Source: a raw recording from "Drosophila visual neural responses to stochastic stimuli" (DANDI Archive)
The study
The authors alter ion channel expression in single neuron types of the fly's motion-detection circuit and ask how the timing of excitatory and inhibitory inputs relates to the speed tuning of motion detection.

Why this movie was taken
It is one of many recordings made to measure responses of individual cell types to visual stimuli; nobody chose it for what it shows, and it may be uneventful. It comes from a living female control fly with no manipulation listed; other flies in the set carry RNAi against slowpoke or cacophony in Tm3. Axons of Tm3 neurons (excitatory medulla inputs to T4) in the optic lobe express GCaMP6f (brighter when calcium rises), imaged by two-photon at 930 nm. One greyscale panel. The clip is a 59.69 s excerpt (raw frames 3561-4340 of 11369), 4 raw frames averaged per frame, about 0.31 s apart, so faster changes are blurred. Times assume 13 Hz; the series header says 3 Hz, taken to be an error. Lightly smoothed, fixed contrast, enlarged 2x; apparently already motion-corrected, so jumps or black margins may appear. Horizontal stripes or uniform flicker are probably stray stimulus light. Scale, orientation and the stimulus shown are not recorded.

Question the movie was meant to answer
How does calcium in control Tm3 axons vary over time during a visual stimulus session?

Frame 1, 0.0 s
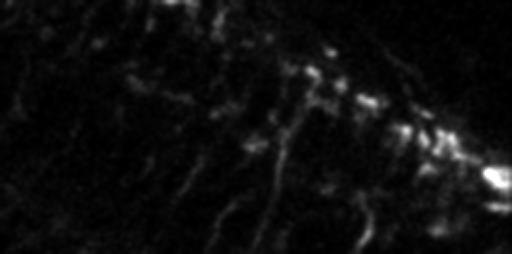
Tm3 neurons carry brightness-increase (ON) signals through the fly's medulla. From other work, their dendrites collect input from lamina neurons, especially L1, and their axons release acetylcholine onto T4 dendrites in medulla layer M10 before continuing to the lobula. T4 compares this fast excitation with differently timed excitatory and inhibitory inputs to compute motion direction. When a Tm3 cell depolarises, voltage-gated channels such as cacophony admit calcium that drives transmitter release, while the calcium- and voltage-activated potassium channel slowpoke helps repolarise the membrane. This control fly should keep both, so its GCaMP6f signal provides a reference for how Tm3 axons follow light over time.

At this moment the axons show the strongest signal in a row of compact swellings along an oblique band, probably terminals from neighbouring columns in one medulla layer. Thin, dimmer neurites run roughly crosswise to it, and one forks as it reaches the band, as expected of axon shafts joining their arbors. The terminals differ greatly in brightness, but one frame cannot separate higher calcium from more indicator, greater volume or better focus. Whether they are resting or responding to a stimulus therefore remains open until their signals change.

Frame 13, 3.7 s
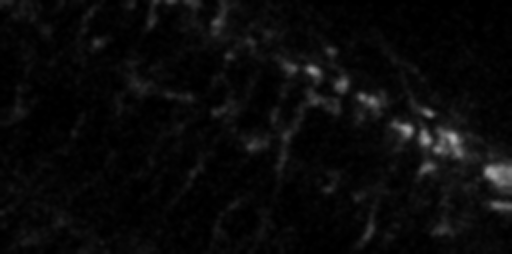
Calcium in the Tm3 terminals probably rises and falls over this interval, with different columns fading at different times. By 0.6 s GCaMP6f has fallen about 40% in the largest terminal and a third in the dense cluster, while terminals next to the fork change little. A second high follows near 1.8-2.2 s, then a drop by 2.5 s. At 3.1 s the largest terminal and its nearer neighbours recover, while terminals near the fork hardly do, and by 3.7 s the fork side has lost about half of its 2.2 s signal. Shared changes would fit columns receiving common light input through L1, with brief calcium entry followed by clearance; the uneven recovery could reflect local differences in input.

The forked axon shaft fades in step with the terminals beside it, while a thin neurite on the far side of the band keeps its signal along with the still-active largest terminal. Falling calcium in some axons and not others therefore explains the loss at least as well as a small focal shift. Without the stimulus record, light-driven and spontaneous activity cannot be separated.

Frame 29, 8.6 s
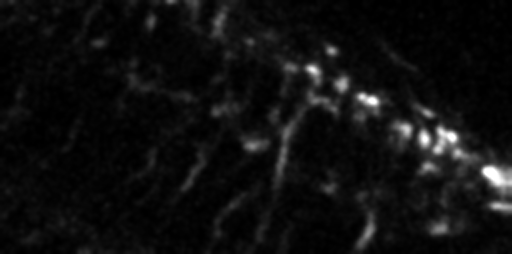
Tm3 axons most likely go through a quiet spell and then a strong, shared calcium rise that starts near the fork. GCaMP6f falls along the terminal row until about 5.2 s and stays low until 7.7 s, with only a slight lift near 7.1 s. Terminals around the fork lift first, at 8.0-8.3 s, when the largest terminal has barely moved; at 8.6 s the largest terminal nearly triples within about 0.3 s and most of the row is far brighter than at 3.7 s. The rise fits many columns depolarising and opening voltage-gated calcium channels, as a brightness increase would cause, with drive perhaps reaching the fork side a fraction of a second earlier. The slower fall before it fits clearance plus indicator decay.

The forked axon shaft brightens from 8.0 s with the terminals beside it, and several thin neurites follow, so the rise is not confined to terminals. A branched neurite farther from the bright end of the row barely changes and the dark surround stays dark, arguing against uniform stray light and suggesting local differences in input. The largest cluster resolves into sharper spots, so a focal shift may contribute a little.

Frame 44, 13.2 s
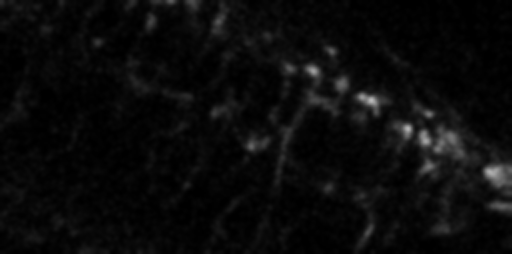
Calcium in the Tm3 terminals probably stays elevated for about four and a half seconds, fluctuating throughout, before falling. GCaMP6f dips across much of the row at 9.2 s, exceeds its first peak in the dense cluster by 9.8 s, dips again near 10.8 and 12.3 s and recovers each time until 12.6 s. By 13.2 s the largest terminal and dense cluster have lost about half their signal or more. Renewed depolarisation, repeatedly topping up calcium, would explain a plateau outlasting the indicator's usual decay; once that drive weakens, pumps and exchangers clear the calcium. Slowpoke may help by repolarising the membrane, but this recording cannot show its contribution.

The fall is widely shared: the forked shaft and the terminal cluster off the main row dim along with it, and only the faint branched neurite beyond changes little. The columns therefore probably lose their drive nearly together. Several structures soften slightly at 9.2 s and some at 13.2 s, so a small focal shift may deepen those two drops, although the terminals keep their shapes.

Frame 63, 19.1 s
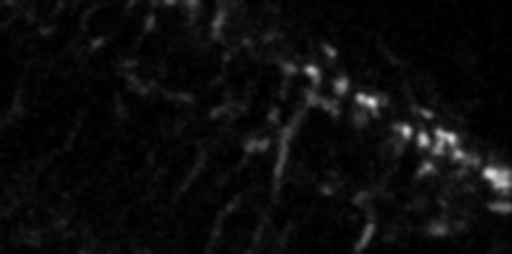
Tm3 axons probably go through a second quiet spell and then another shared calcium rise, which arrives in steps. About two thirds of the GCaMP6f fall is over by 13.2 s; the rest follows by 14.2 s, and the row stays low through 17.8 s, as expected once depolarising drive stops and pumps clear calcium. The forked shaft and row lift at 18.2 s and most terminals are clearly bright by 18.5 s, after which they hold nearly level to 19.1 s while the largest terminal is still creeping upward. Terminals beside the fork are proportionally furthest along at 18.5 s, so drive may reach neighbouring columns at slightly different times, or entry and clearance may briefly balance.

The two rises come roughly ten seconds apart, so a repeating stimulus is possible, but two cycles cannot rule out spontaneous activity. The off-row cluster beside the shaft joins the rebound, and the branched neurite beyond it brightens only briefly near 18.5 s. The dense cluster looks much the same in shape when dim at 18.2 s and when bright, so focus alone does not set its brightness.

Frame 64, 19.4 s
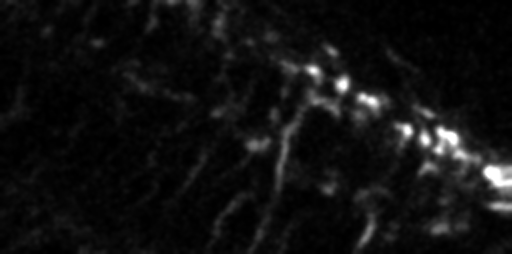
Calcium in the Tm3 terminals probably takes a second, faster step upward after the near-level stretch before it. Within about 0.3 s GCaMP6f rises by roughly two thirds in the largest terminal and dense cluster, and it doubles in one terminal beside the fork, while two brighter neighbours there gain about a third. Calcium entry therefore outpaces clearance along the whole row, as expected if a fresh depolarisation opens more voltage-gated channels. The unequal gains are not ordered simply along the row, so columns probably differ in drive or in how strongly they answer it.

The forked shaft brightens along its length, and the off-row cluster beside it gains about 40%, so the step reaches axons and neighbouring arbors too. The branched neurite beyond them is hard to tell from its usual flicker, and the dark surround stays dark, which argues against uniform stray light. Several terminals and thin neurites look sharper as well, but the dense cluster is no crisper than before, so focus probably adds little to the increase.

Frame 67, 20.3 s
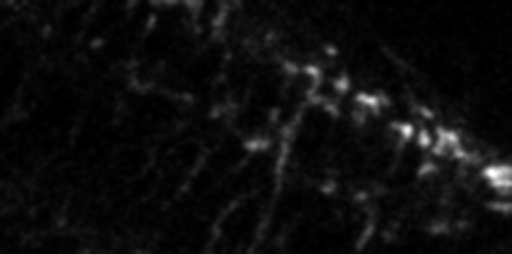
Tm3 terminals have probably passed the crest of the second calcium rise, with clearance now outpacing entry in most of the row. GCaMP6f already falls in the densest part of the row at 19.7 s and declines in steps to 20.3 s, so 19.4 s was its peak. Weakening depolarisation would close voltage-gated channels and let pumps and exchangers lower calcium. The terminals stay clearly visible, so entry may be reduced rather than stopped, although indicator decay also slows the fall.

The timing is uneven. One terminal beside the fork holds most of its signal until about 20.0 s and then drops sharply, and the off-row cluster beside the shaft keeps rising while the row falls, peaking near 20.0 s before it too declines. Opposite trends in neighbouring structures could not come from a change in illumination and fit columns driven at slightly different times. The branched neurite farther out stays within its usual flicker. The terminals also stay resolved as they dim, favouring calcium over defocus.

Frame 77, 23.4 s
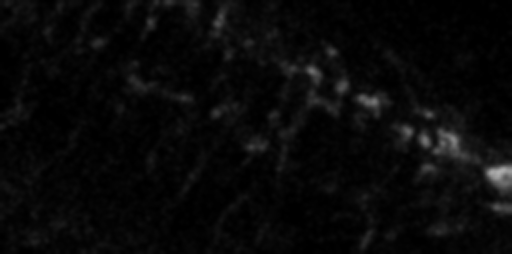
Tm3 terminals probably receive one more burst of drive before this second active period ends. GCaMP6f keeps falling until about 21.2 s, then climbs again in the dense cluster and largest terminal to a lower crest near 22.8 s. It drops across the row by 23.4 s, a pace GCaMP6f could follow if calcium entry stopped abruptly and clearance took over. Between four and five seconds of elevated signal with a dip, then a fall, resembles the first active period about ten seconds earlier. That strengthens the case for a repeating stimulus, though spontaneous activity remains possible.

The forked shaft hardly joins the rebound and sinks to its quiet level by 23.4 s. The terminals near the fork recover only modestly over the same seconds, so weak late drive to that axon is a likelier reason than defocus. The far end of the row carries most of the rebound, and the largest terminal stays well above its quiet level at 23.4 s when the fork side is already back at baseline. Columns therefore probably differ in how they divide their response between early and late drive.

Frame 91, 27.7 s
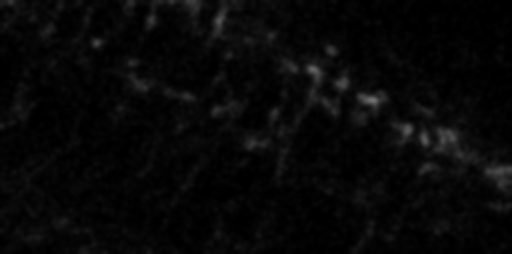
Tm3 terminals probably enter a third quiet spell, with calcium clearance exceeding entry and no new shared burst. The largest terminal holds its GCaMP6f signal until 24.0 s, even brightening slightly, then drops by 24.9 s and declines more slowly to its dimmest at 27.7 s. The dense cluster loses most of its remaining signal by about 25 s and then stays low, while terminals nearer the fork change little. So the drop at 23.4 s was not the end of activity everywhere: the largest terminal outlasted its neighbours. Its slow tail runs for seconds, whereas GCaMP6f in cultured presynaptic terminals decays with a time constant of roughly 0.3 s after one action potential (PMC6477507), so weak calcium entry probably tapers off there.

Quiet spells have now come roughly ten seconds apart three times, making a repeating stimulus more likely, though not proven. The forked shaft stays at its low quiet level throughout, in keeping with the terminals beside it, so axon and terminals on that side appear to rest together.

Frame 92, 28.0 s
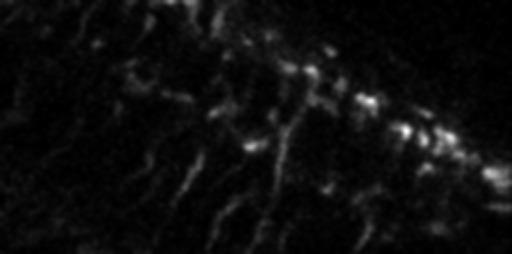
Tm3 axons probably begin a third shared calcium rise, ending the quiet spell within about 0.3 s. GCaMP6f more than doubles through the dense cluster, its nearest terminals and the largest terminal, and roughly doubles beside the fork, as expected if many columns depolarise together and calcium entry abruptly outpaces clearance. The largest terminal nevertheless reaches only about half of its earlier crests, so its column probably gets less of this first drive. Strong rises now begin near 8, 18 and 28 s, so the roughly ten-second spacing makes a repeating stimulus the likelier driver, though its identity remains unknown.

The forked shaft triples in signal and can be followed much farther from the terminals, several parallel neurites emerge from near-darkness, and the off-row swellings near the shaft more than double. Even the faint branched neurite farther out brightens by about a third, where it barely answered the first rise. The response therefore reaches axons and arbors well beyond the row this time, perhaps because the drive covers other columns. The dark surround does not brighten, so stray light is not the cause; a small return toward focus could add to the clarity of the finest processes.

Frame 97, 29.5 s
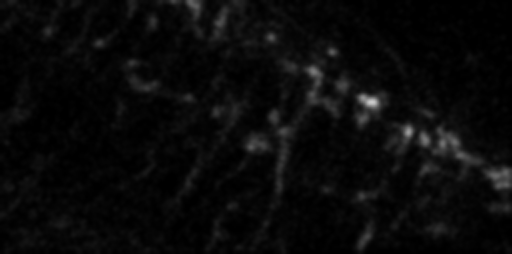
Tm3 terminals probably pass the crest of the third calcium rise almost at once, and clearance then gains on a tapering calcium entry. GCaMP6f barely changes by 28.3 s, then declines steadily through the dense cluster and, starting slightly later, through the largest terminal; both have lost nearly half by 29.5 s. The fall takes over a second, longer than GCaMP6f decay alone would usually need, so drive is more likely weakening than stopping abruptly. Both earlier active periods also dipped soon after their first peak before recovering, so this may be a dip rather than the end of the response.

The bright terminal between the fork and the dense cluster holds most of its signal, while the forked shaft and the off-row swelling beside it lose about a third, so drive probably weakens by different amounts among columns. The branched neurite farther out slips part of the way back from its brief rise. Most row terminals stay resolved as they dim, favouring falling calcium. A thin process below the dense cluster becomes easier to see and the off-row swelling changes shape, so a small focal shift may contribute too.

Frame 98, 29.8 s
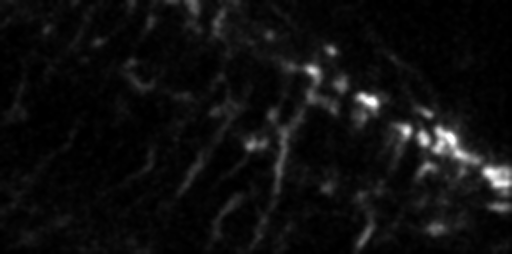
Tm3 terminals receive a fresh burst of drive, which supports reading the preceding fall as a dip within the third active period rather than its end. Within about 0.3 s, GCaMP6f more than doubles through the dense cluster and nearly triples in the largest terminal, far faster than the fall of more than a second before it. That asymmetry fits calcium rushing in through voltage-gated channels as the terminals depolarise again, against slower clearance and indicator decay. All three active periods now show an early peak, a dip and a rebound, as a stimulus with several brightness steps could produce, although intrinsic rhythm is not excluded.

The largest terminal now far exceeds its level at the start of this period, while the bright terminal nearer the fork, which had lost less, gains by about half. Columns therefore probably weight the early and later drive differently. The swelling beside the shaft resolves into two spots and brightens by over a third, and the shaft recovers too, but the branched neurite farther out does not change. Terminals and an arched process below the cluster look sharper, yet the cluster's own detail is no crisper than at 29.5 s, so focus probably explains little of the jump.

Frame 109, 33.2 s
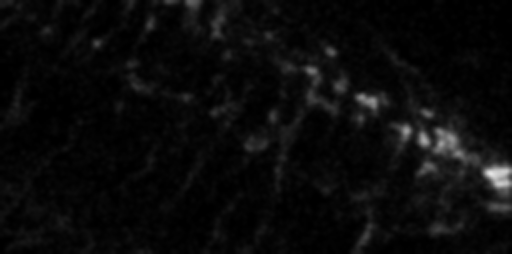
Tm3 terminals probably sustain the third active period through repeated bursts of drive until calcium clearance wins near 33 s. GCaMP6f climbs further to a crest at 30.2 s in the dense cluster and slightly later beside the fork, sags by 31.1 s, then rebounds within about 0.3 s. The largest terminal now reaches its highest level of this period, while the cluster's second crest stays below its first and the fork terminals regain little. A smaller bump follows at 32.6-32.9 s at the far end of the row only. Such quick returns suggest renewed calcium entry, and their unequal size suggests that drive moves from the fork-side columns toward the far end, or that the terminals adapt differently.

The row then drops by 33.2 s, with the largest terminal staying bright and outlasting its neighbours as it did near 24 s. This makes roughly five seconds of activity, close to the earlier two periods and consistent with a repeating stimulus. The row terminals keep their shapes as they dim, so falling calcium is the better explanation for most of the drop, and the forked shaft fades in step with the terminals beside it. The swelling beside the shaft turns ring-like, so a small focal shift may add to its loss.

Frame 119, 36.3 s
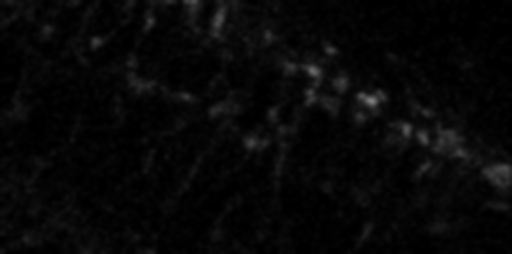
Tm3 terminals probably settle into a fourth quiet spell as drive tapers and pumps and exchangers clear calcium faster than it enters. The largest terminal holds its GCaMP6f signal until 33.8 s, then declines over about 2.5 s to its dimmest by 36.3 s, while the dense cluster fades gradually from the start. This fall is longer than GCaMP6f decay alone would usually give, so some calcium entry probably lingers.

The largest terminal also outlasted its neighbours and then tailed off slowly at the previous offset, near 24 s. That repetition makes chance drift a weaker explanation and suggests later-ending drive or slower calcium handling there. Terminals near the fork and the off-row branched neurite change little, so the loss is local to part of the row. The recurring quiet spell keeps the roughly ten-second rhythm, favouring a repeating stimulus. However, the largest terminal loses its internal detail and the swelling beside the shaft changes shape, so a focal shift probably deepens the fall.

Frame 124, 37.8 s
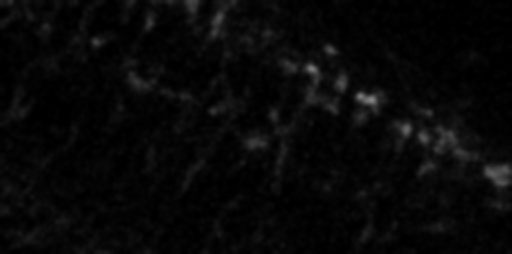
Tm3 terminals stay in the fourth quiet spell, with calcium entry and clearance probably close to balance at a low level. The largest terminal's slow GCaMP6f decline has stopped. It wavers at about its 36.3 s level until 37.2 s and looks slightly brighter at 37.5 and 37.8 s, a gain too close to frame-to-frame flicker to call renewed drive. The dense cluster stays low, and the bright terminal between it and the fork holds its signal. Brightness differences that persist during quiet probably owe much to indicator amount and terminal volume, though unequal resting calcium is possible.

The forked shaft and swelling beside it sharpen and soften without a shared terminal response, as small focal shifts would produce. If a stimulus repeats about every ten seconds, the next strong rise should come near 38 s; its absence would weaken that idea.

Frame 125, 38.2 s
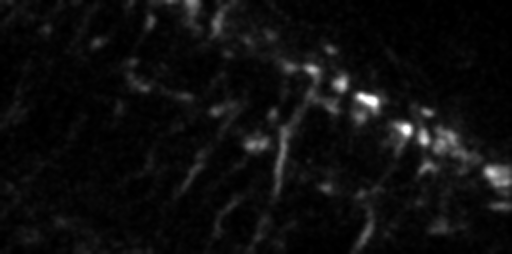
Tm3 axons probably begin a fourth shared calcium rise, meeting the timing test set in the previous note. Within about 0.3 s, GCaMP6f jumps along most of the terminal row, as expected when many columns depolarise together and calcium entry outpaces clearance. Strong rises near 8, 18, 28 and now 38 s make a repeating stimulus the leading explanation, though a regular internal rhythm is not excluded.

The gain is strongest in the bright terminal between the fork and the dense cluster and in the cluster's nearest terminals, which more than double or triple. The cluster's far part and the largest terminal only double, to about half of the largest terminal's earlier crests, so drive or responsiveness probably differs among columns, again favouring the fork side at the start.

The forked shaft triples in signal, the off-row swelling beside it doubles, and parallel neurites emerge together; a thin process now runs from a cluster terminal toward one of them, probably its axon. The branched neurite farther out brightens by about a third, as it did at 28.0 s, so arbors outside the row join these two rises. The dark surround stays dark, which excludes general stray light, and axonal calcium is the simplest reading.

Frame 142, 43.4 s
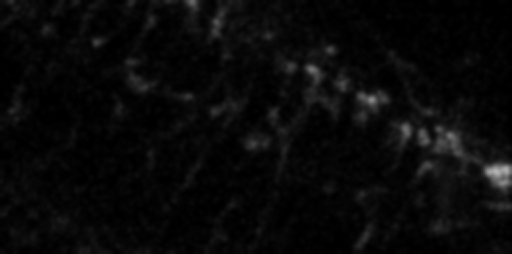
Tm3 terminals probably go through a fourth active period that again has an early peak, a dip, a rebound and a fall, which strengthens the case for a repeating stimulus. The bright terminal nearer the fork crests at 38.5 s, and the forked shaft and off-row swelling reach their strongest signal so far at 38.5-38.8 s. GCaMP6f then eases along most of the row to a trough around 39-40.5 s and climbs to a second crest near 42 s as renewed depolarisation lets calcium entry outpace clearance. By 43.4 s the row has dropped sharply after about five seconds of activity.

Columns weight the two phases differently. The fork-side terminal, shaft and off-row swelling are strongest early and recover only partly, the dense cluster is highest near 41.8 s, and the largest terminal nearly doubles its early level near 42.2 s, again fading last. Drive may move from fork-side columns toward the far end, or their terminals may handle calcium and adapt differently.

The branched neurite off the row slips back after its early rise and then fluctuates, with no consistent opposition to the row. By 43.4 s the forked shaft is back at its quiet level along with the terminals beside it.

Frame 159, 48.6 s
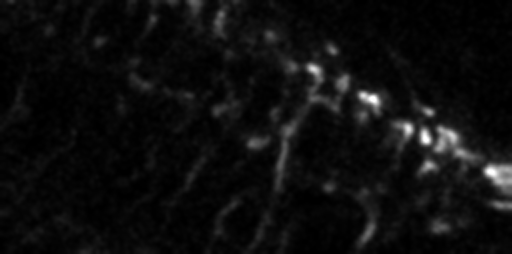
Tm3 axons probably complete a fifth quiet spell and then begin a fifth shared calcium rise, again about ten seconds after the last. GCaMP6f keeps falling along the row after 43.4 s. The largest terminal stays above its quiet level until about 45 s, fading last as at 24 and 33 s, which supports later-ending drive or slower calcium clearance there. The row then stays low through 47.7 s, with clearance balancing any residual entry.

The rise is spread over about half a second: terminals near the fork and beside the cluster lift slightly at 48.0 s and nearly double their quiet level by 48.3 s, while the largest terminal is only beginning to climb and joins strongly at 48.6 s. By then the whole row is bright, as expected when many columns depolarise and open calcium channels. The order repeats the fork-first start seen near 8 s, and the regular spacing further favours a repeating stimulus.

The off-row branched neurite rises only slightly above its usual flicker, unlike at 28 and 38 s. The forked shaft brightens from 48.0 s in step with the terminals beside it, so calcium in the axon is a sufficient explanation for its reappearance.

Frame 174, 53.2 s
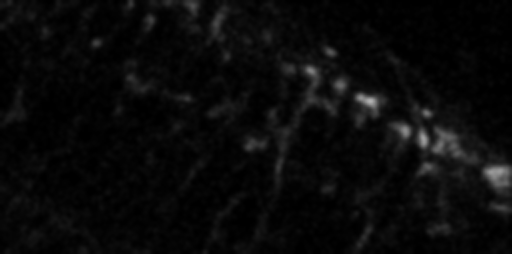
Tm3 terminals probably run through a fifth active period with the same broad order: early peak, dip, rebound and fall. GCaMP6f in the dense cluster and largest terminal is still high at 49.2 s, sags by 50.2 s, then climbs to a second crest near 51.7 s, as expected if renewed depolarisation briefly lets calcium entry outpace clearance. The largest terminal rebounds earliest, already brightening again at 50.5 s while its neighbours recover more slowly. By 53.2 s the row has dropped after about five seconds of activity, further favouring a repeating stimulus.

Columns weight the two phases differently, but not as a simple sequence. The terminals at the fork and the forked shaft are brightest early and recover only part of it, while the dense cluster and largest terminal go higher in the rebound. The bright terminal between fork and cluster now rebounds fully, cresting near 52.6 s when the cluster and largest terminal are already falling. A wave of drive always running from the fork outward would not produce that, so local stimulus content or adaptation is a better guess.

The terminals keep their detail through the dip at 50.2 s, so falling calcium is the main explanation. The off-row branched neurite again changes little.

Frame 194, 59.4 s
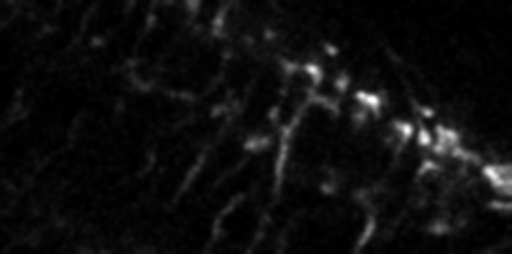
Tm3 axons complete a sixth quiet spell and then begin a sixth shared calcium rise, keeping the roughly ten-second rhythm. GCaMP6f falls along most of the row by 53.8 s. The largest terminal loses most of its signal with the rest by 53.5 s and then lingers slightly above its quiet level until about 55.5 s, a weaker version of the tail seen near 24, 33 and 44 s. The row stays low through 57.8 s, lifts at 58.2 s and is bright by 58.5 s, as expected when many columns depolarise together and calcium entry outpaces clearance.

This period fluctuates early: the row sags by 59.1 s, most in the largest terminal, and rebounds within about 0.3 s at 59.4 s, with the gain strongest beside the fork and in the cluster's nearest terminals. A second burst of calcium entry is the likely cause, arriving sooner than the rebounds of the two preceding periods. Six similar cycles strongly favour a repeating stimulus, though only its record could exclude internal rhythm.

The largest terminal shows a clear ring at 56.3 s while still dim, so defocus alone cannot explain the quiet spell. The shaft and parallel neurites brighten again with the rise, in step with the fork-side terminals, and the off-row branched neurite barely changes.

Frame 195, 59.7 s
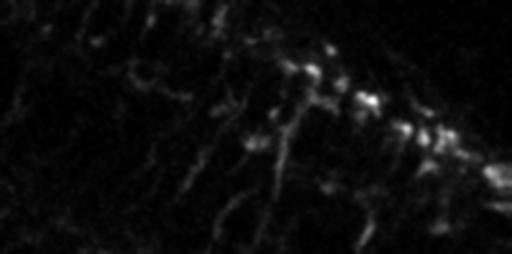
Tm3 terminals have probably passed the second peak of the sixth active period, with clearance again outpacing calcium entry. Within about 0.3 s, GCaMP6f falls by about a quarter in the dense cluster and by nearly a third in the largest terminal, while the bright terminal between the fork and the cluster keeps most of its signal. This period already dipped near 59.1 s and rebounded at 59.4 s, so the new fall is a second fluctuation; the clip ends before showing whether it recovers. The fork side holding on while the far end falls fits the different weighting of early and late drive among columns.

A thin process beside the cluster nearly vanishes and the forked shaft dims, yet the cluster's own detail stays as crisp as before, so falling calcium probably accounts for most of the change, with at most a small focal shift. The off-row branched neurite dims no more than its usual flicker.

Across the minute, these control axons show shared calcium rises about every ten seconds, with column-specific timing. A repeating stimulus is the likeliest cause, but the movie cannot identify it or isolate the contributions of cacophony and slowpoke.

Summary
Tm3 neurons carry brightness-increase signals through the medulla. From other work, depolarised Tm3 terminals admit calcium through voltage-gated channels and probably release acetylcholine onto T4 dendrites (PMC5435463). Here GCaMP6f reported calcium rising and falling together across a row of terminals, probably in neighbouring columns.

Activity was already under way at 0 s, fluctuated until about 3.7 s and then fell into a quiet spell. Shared rises began near 8.0, 18.2, 28.0, 38.2, 48.0 and 58.2 s. The five complete active periods lasted roughly four and a half to five seconds, each with an early peak and at least one dip and rebound, before a quiet spell in which clearance outpaced entry. The number and size of the fluctuations differed between periods. The sixth had dipped, rebounded and begun to fall again when the clip ended.

Terminals and axons near the fork tended to respond early, the largest terminal late. The forked shaft and thin neurites brightened and faded with particular groups of terminals, and the terminals kept similar shapes when bright and dim, so calcium explains most of the change; small focal shifts remain possible in single frames.

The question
The movie largely answers the question. Calcium in these control Tm3 axons varies in repeated, shared cycles of about ten seconds, rather than drifting or staying steady. The clearest evidence is the abrupt rises between 27.7 and 28.0 s and between 37.8 and 38.2 s, the rebound between 29.5 and 29.8 s, and the low signal around 17.2, 36.3 and 47.7 s, which returns to nearly the same level each time. Quiet-to-active brightness changes about 2.5-fold in the largest terminal, while the dark surround hardly changes.

Two other control flies support an external timer. One repeats the ten-second rhythm throughout; the other has two strong rises ten seconds apart and only weak ones later. Their clear rises fall at close to the same point of the ten-second cycle, counted from the start of the session, as in this fly. A free-running internal rhythm would not be expected to line up across animals, so a repeating stimulus is by far the likelier cause.

Without a stimulus record, no rise can be assigned to a light step. Averaging over about 0.3 s hides response onset, the frame rate is assumed, and the largest terminal is cut by the image border and partly saturated at its peaks, so its amplitudes are lower limits. With no RNAi comparison made here, nothing isolates slowpoke or cacophony.

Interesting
1. The largest terminal keeps a calcium signal for one to three seconds after its neighbours near 24, 33 and 44 s, weakly near 54 s, and not near 13 s. It may receive drive that ends later, since a fixed slowness of clearance should appear at every offset. Confidence that it outlasts them is fairly high, but confidence in the cause is low. Map its receptive field, then compare normalised decay after identical brief flashes.

2. Fork-side terminals and the forked shaft put more of their response early, while the largest terminal favours the rebound (31.4, 42.2, 51.7 s); averaged over each complete period its signal is centred 0.4-1.2 s later than that of the fork terminal. A moving or changing pattern could reach columns at different times, or they could adapt differently. The bright middle terminal rebounded fully near 52.6 s, so a simple sweep is not enough. Confidence in the lag is fairly high. Align traces to full-field flashes and to moving edges in opposite directions.

3. The off-row branched neurite is only weakly coupled to the row. It brightened by about a third at 28.0 and 38.2 s, when the off-row swelling beside the shaft also responded strongly, and rose little in other periods; it did not respond in the opposite sense. It may view another part of space or belong to a different Tm3 compartment. Confidence is moderate. Co-express a calcium-insensitive red marker, correct for axial movement and trace its connections.

